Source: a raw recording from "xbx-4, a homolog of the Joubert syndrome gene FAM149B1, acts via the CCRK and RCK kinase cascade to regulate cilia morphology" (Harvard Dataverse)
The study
The authors examine XBX-4, the worm homolog of the Joubert syndrome protein FAM149B1, in sensory cilia of live C. elegans, wild type or mutant for dyf-18 (DYF-18 is the worm CCRK kinase).

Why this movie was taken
It is one of many recordings collected to make kymographs and measure particle velocities in amphid, phasmid and AWA cilia. All recordings were deposited, including those filed as not moving or discarded, so movement should not be assumed. This one shows a wild-type tail at the phasmid cilia. Grey is XBX-4::GFP, expressed from the xbx-4 promoter (promoter and tag order inferred from the file name); dendrites and autofluorescence may also appear. Single focal plane, one channel (488 nm), 0.133 µm per pixel, 268 frames about 0.301 s apart, 0 to 80.3 s. No stimulus is recorded; age, immobilisation and orientation are unknown. Lightly smoothed, fixed contrast with gamma 0.58 (brightest spots may clip), no bleach correction. The stack was probably motion-aligned, so shifting black edges and whole-image jumps or rotations can be artefacts.

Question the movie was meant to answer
Where is XBX-4::GFP in wild-type phasmid cilia, and do any particles of it move along them, in which direction and how fast?

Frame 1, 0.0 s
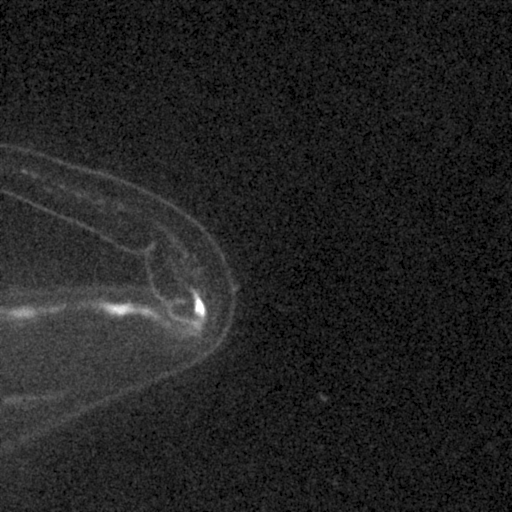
Phasmid neurons PHA and PHB sense chemicals in the worm's tail. Each sends a dendrite backward to a cilium about 8 µm long (PMC11043347) that reaches a pore formed by sheath and socket glia. In other work, kinesin-II and OSM-3 carry IFT trains outward along the cilium's microtubules at roughly 0.7 µm/s in the middle segment and 1.2 µm/s in the distal segment, and dynein returns them at about 1 µm/s. DYF-18 (CCRK) activates DYF-5 to restrain ciliary length, and genetic work has XBX-4 regulating DYF-18 (PMC9391949). The recording asks whether XBX-4::GFP sits at the base or along the shaft, and whether it travels like IFT cargo, which would advance about 0.2 to 0.4 µm per frame.

XBX-4::GFP is concentrated in a compact wedge and in two elongated patches along a fainter strand that runs back through the body toward it. The tail is most simply read as folded: the body turns sharply beside the wedge, the slender, granular tail spike runs back alongside it, and the branched line on the inner side of the bend is probably buckled cuticle. The rounded end is then the outside of a bend, not the tail tip, and the wedge's narrow end points into the spike. In other wild-type tails the cilium likewise tapers toward the tail tip, so the wedge is probably ciliary and the strand dendritic, though no base or membrane marker proves it. Diffuse haze probably includes tissue autofluorescence. A single frame says nothing about transport.

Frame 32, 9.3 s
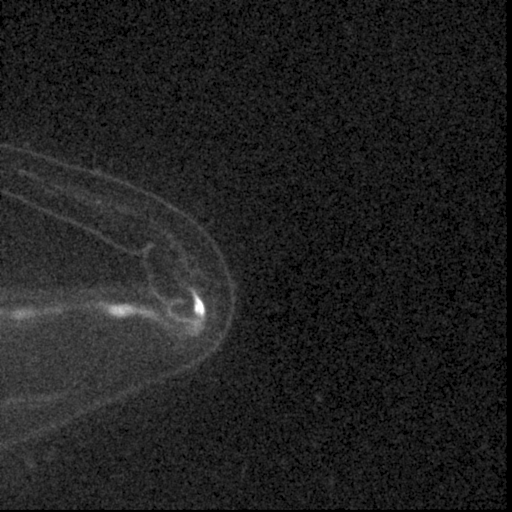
The main XBX-4::GFP pools hold their places. Over 9 s the wedge and the two strand patches stay within about 0.2 µm of their starting spacing, while a train carried at 0.7 to 1.2 µm/s would cover about 6 to 11 µm, roughly a phasmid cilium's length. These accumulations are therefore not themselves trains in transit. They are more likely anchored or retained protein, or pools whose molecules exchange while the overall amount stays steady; intensity alone can't separate these.

Over the first 4 s the patches dim by about 7 to 8% and the surrounding tissue by about 6%, which fits bleaching. Then at 9.3 s the near patch drops by about 15% and the far one by about 25% within one frame, while the wedge keeps its brightness. That is far too abrupt for bleaching and happens in both patches at once, so the strand has probably begun to move out of focus rather than lost XBX-4. No particle can be followed between the pools, even from one 0.3 s frame to the next.

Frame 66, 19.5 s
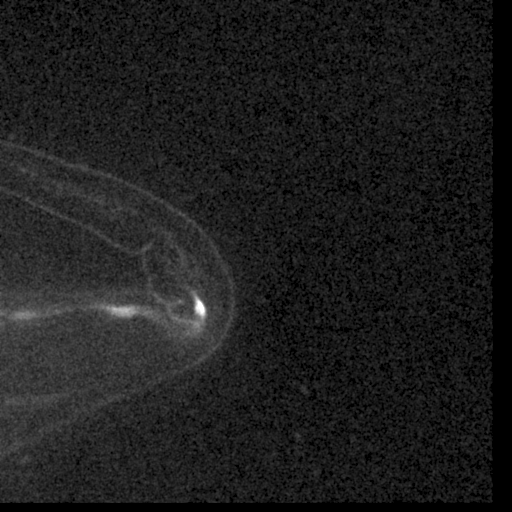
The tail jerks at about 9.6 s, and XBX-4::GFP stays in the same pools through it. For one frame the strand and the fine cuticle lines blur and both patches fall to a little over half their brightness, while the wedge hardly dims. Sharpness returns in the next frame, with the whole tail displaced by roughly 1 µm, judging from the image borders. So the strand probably lies at a slightly different depth from the wedge, and its brightness depends on how the tail is held.

The tail doesn't return exactly to its former pose. Both patches end about 0.15 to 0.25 µm to one side of where they were relative to the wedge, and they stay dimmer, by about 14% and 20% against about 3% for wedge and tissue. A lasting tilt explains this simultaneous step better than XBX-4 leaving both patches at once. Neither patch slides along the strand, which supports retention at fixed sites, whether by stable anchoring or by binding and release in balance. I can follow no discrete particle in either direction.

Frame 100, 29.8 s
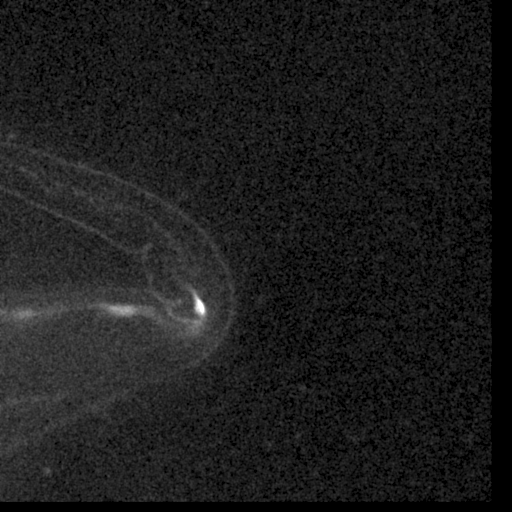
XBX-4::GFP still occupies the same three pools now that the tail has come nearly to rest. The patches shift by less than 0.1 µm relative to the wedge over these 10 s. Even a bulk drift of 0.05 µm/s, far slower than IFT, would have carried them about 0.5 µm, so the pools are not creeping along the strand as slow-moving clusters. This favours retention at particular sites, though individual molecules could still be exchanging.

The patches, wedge, tissue and cuticle all lose brightness gradually, with no further step like the one at the jerk, so bleaching is the simplest cause. The wedge's tapered end dims with the rest and doesn't lengthen, so XBX-4 isn't visibly extending along the cilium. No discrete particle can be followed between pools or along the wedge.

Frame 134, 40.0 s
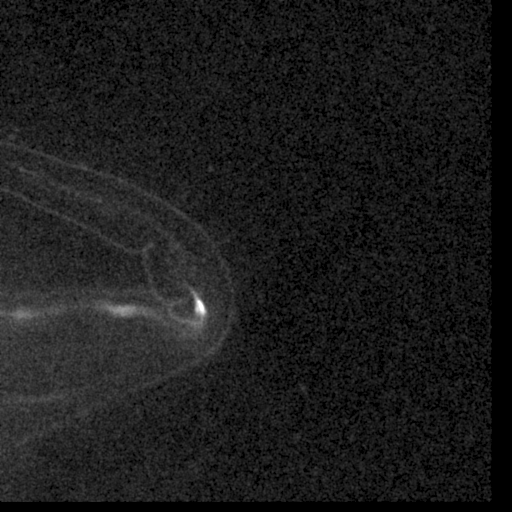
XBX-4::GFP stays in the same three pools, so the distribution is steady at 40 s. The wedge and both strand patches keep their positions relative to each other to within about 0.1 µm, and no discrete particle can be followed between them or along the wedge. Retention at fixed sites remains the best reading, with any IFT-borne fraction too faint to stand out from the bright standing pool.

The gradual dimming continues in all pools and in the tissue, and the buckled cuticle beside the wedge keeps its outline and contrast, so there is no sign of a new focus change. The wedge's tapered end looks more drawn out mainly because its bright core is shrinking as it dims. Stable patch positions can't by themselves tell local XBX-4 enrichment from a process that lies closer to focus there. A membrane or base marker would be needed to settle it.

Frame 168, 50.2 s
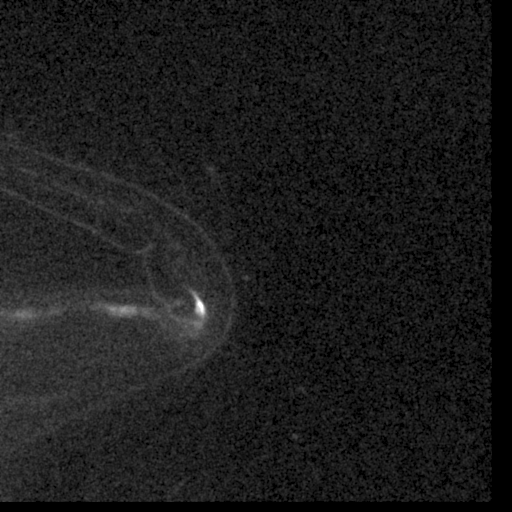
XBX-4::GFP remains in the same three pools, so the steady distribution now spans 50 s, including recovery from the early jerk. The pools' spacing doesn't measurably change over this interval, and I can follow no discrete particle between them. If the pools exchange protein, arrival and loss must be nearly balanced apart from bleaching.

Each pool loses a further 5 to 8% of its brightness, much as the surrounding tissue and cuticle do. The wedge looks thinner because less of it is now saturated, while the lining of the inner bend fades only in step with the rest. None of this is evidence that XBX-4 is spreading along the cilium or that the focal plane has moved. Retention explains the bulk of the signal, although clipping in the wedge's core could still hide a small moving fraction there.

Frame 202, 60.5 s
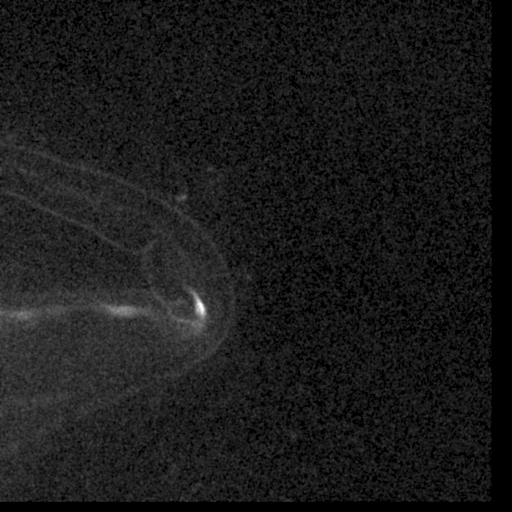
XBX-4::GFP keeps the same steady distribution through 60 s: the wedge and both strand patches stay put, and no discrete particle can be followed along the strand or the wedge. The broad, faint link between the nearer patch and the wedge persists and dims only as the surrounding tissue does, so XBX-4 isn't draining from it into either pool.

The cuticle on the inner side of the bend and the body outline also keep their positions and fade gradually. The tail is therefore at rest, and this interval offers no new test of whether the patches are local enrichments or parts of a process lying nearer the focal plane. A small spot that becomes visible just outside the cuticle at about 54 to 56 s lies beyond the worm, so it isn't ciliary cargo.

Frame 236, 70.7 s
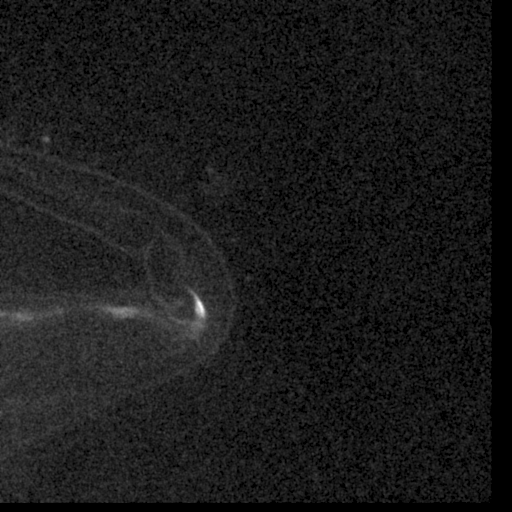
XBX-4::GFP keeps its steady distribution through 70 s: the wedge and both strand patches hold their places to within about 0.05 µm, and I can follow no discrete particle in either direction. The body outline and the cuticle of the inner bend are equally steady, so the tail has neither moved nor visibly changed depth. Spots that vanish or appear outside the cuticle in this interval come and go without any matching change in the worm, so they are probably loose debris.

Two structures run between the nearer patch and the wedge. The thin, sharp curve belongs to the buckled cuticle, since it continues directly into the rest of that outline. The XBX-4 strand is the broader, softer band just beneath it, which curves round to meet the wide end of the wedge. Patch, band and wedge therefore plausibly lie along one dendrite–cilium path, with the wide end of the wedge nearest the dendrite.

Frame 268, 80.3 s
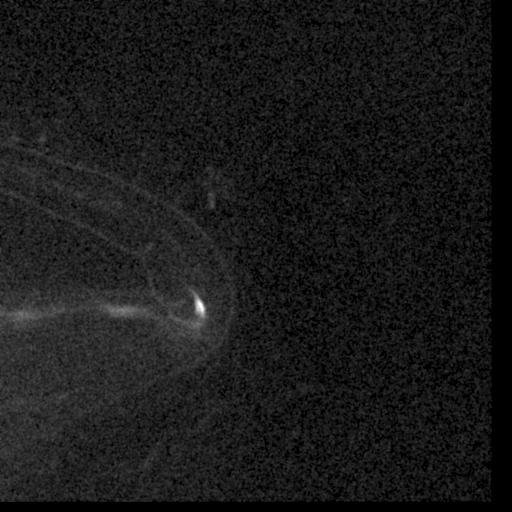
XBX-4::GFP ends the recording in the steady distribution it began with: the wedge and both strand patches keep their places, and no discrete particle can be followed in either direction. Most of the visible protein in this wild-type tail is therefore retained locally over 80 s, or exchanges with arrival and loss in balance. Compared with the opening seconds, the wedge keeps about 60% of its brightness, like the surrounding tissue, while the nearer patch keeps about 40% and the farther one just under half. The wedge's clipping has now almost gone, so its apparent loss is a minimum.

The broad, faint band still joins the nearer patch to the wide end of the wedge, which supports one dendrite–cilium path, but a base or membrane marker is needed to say where the cilium begins.

Followed in every 0.3 s frame, the wedge shows at most a faint tipward tendency near 0.5 µm/s, no stronger than the chance pattern along inert cuticle. Regular particles carrying about 5% of the local signal should have stood out. This doesn't show that XBX-4 is excluded from IFT: in other wild-type tails of this deposit, XBX-4::GFP particles do run toward the narrow ciliary tip at roughly 0.4 to 0.7 µm/s. Photobleaching recovery would test exchange within the pools.

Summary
PHA and PHB each send a dendrite backward to a sensory cilium in the tail. In other work, kinesin-2 motors carry IFT trains outward along these cilia and dynein returns them, and XBX-4 regulates the ciliary kinase DYF-18 (PMC9391949).

Here the tail appears folded, with its slender spike running back beside the body. From the start (0 s) XBX-4::GFP is concentrated in a wedge at the bend, whose narrow end points into the spike, and in two patches along a strand leading toward it. These pools keep their positions to within about 0.3 µm for 80 s. Most visible protein is therefore probably anchored, or exchanges with gains and losses in balance.

The one abrupt event is a tail jerk at about 9.6 s. It blurs the strand for a frame, displaces the tail by roughly 1 µm and leaves the patches 14 to 20% dimmer, probably through a lasting tilt. Otherwise pools, tissue and cuticle fade gradually, as expected from bleaching. A broad, faint band joins the nearer patch to the wedge throughout, which makes a shared dendrite–cilium path plausible but doesn't identify the ciliary base.

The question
The movie answers partly. XBX-4::GFP is in the wedge and two strand patches from 0 to 80.3 s. The wedge is probably ciliary or periciliary, as in other wild-type tails of the deposit where a bright swelling tapers toward the tail tip, and the strand is probably dendritic. No marker separates base, shaft and tip.

No particle can be followed along the wedge or the strand in any 0.3 s frame, so this movie gives no velocity. A faint tipward tendency near 0.5 µm/s in the wedge is no stronger than that along inert cuticle. Regular particles carrying about 5% of the local signal should have been detectable, although early clipping hides the wedge's core. This is not evidence that XBX-4 is immobile in wild type: in three other wild-type recordings, particles move toward the narrow tip, mostly at about 0.4 to 0.7 µm/s. The fold, the short visible stretch of cilium (about 5 µm) and the bright standing pool may hide them here.

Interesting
1. XBX-4::GFP may be graded along the cilium. The wedge is broad where the strand's faint band meets it and tapers toward the tail tip, as in the other wild-type tails. This could mean enrichment near the base, or a process tilting out of focus at the bend. Confidence is moderate. Test with transition-zone and axonemal markers in z-stacks.

2. The wedge keeps about 60% of its brightness while the near patch keeps about 40%. Clipping doesn't explain all of this, because unclipped parts of the wedge also keep 50 to 60%. The jerk accounts for part of the patches' loss, yet the near patch goes on losing more afterward. The wedge's protein might be replenished, or the strand may bleach faster or drift in depth. Confidence is low. Bleach wedge and patches separately and compare recovery.

3. The strand carries two persistent swellings about 13 µm apart rather than even signal. They could be dendritic XBX-4 stores, vesicle-associated protein, overlap of PHA and PHB processes, or parts of a process lying nearer the focal plane; their sharp dimming at the jerk shows that focus matters. I'm fairly confident they are stable, but not of their identity. Label PHA and PHB separately, add membrane and vesicle markers, and check whether the swellings recur between worms and in dyf-18 mutants.

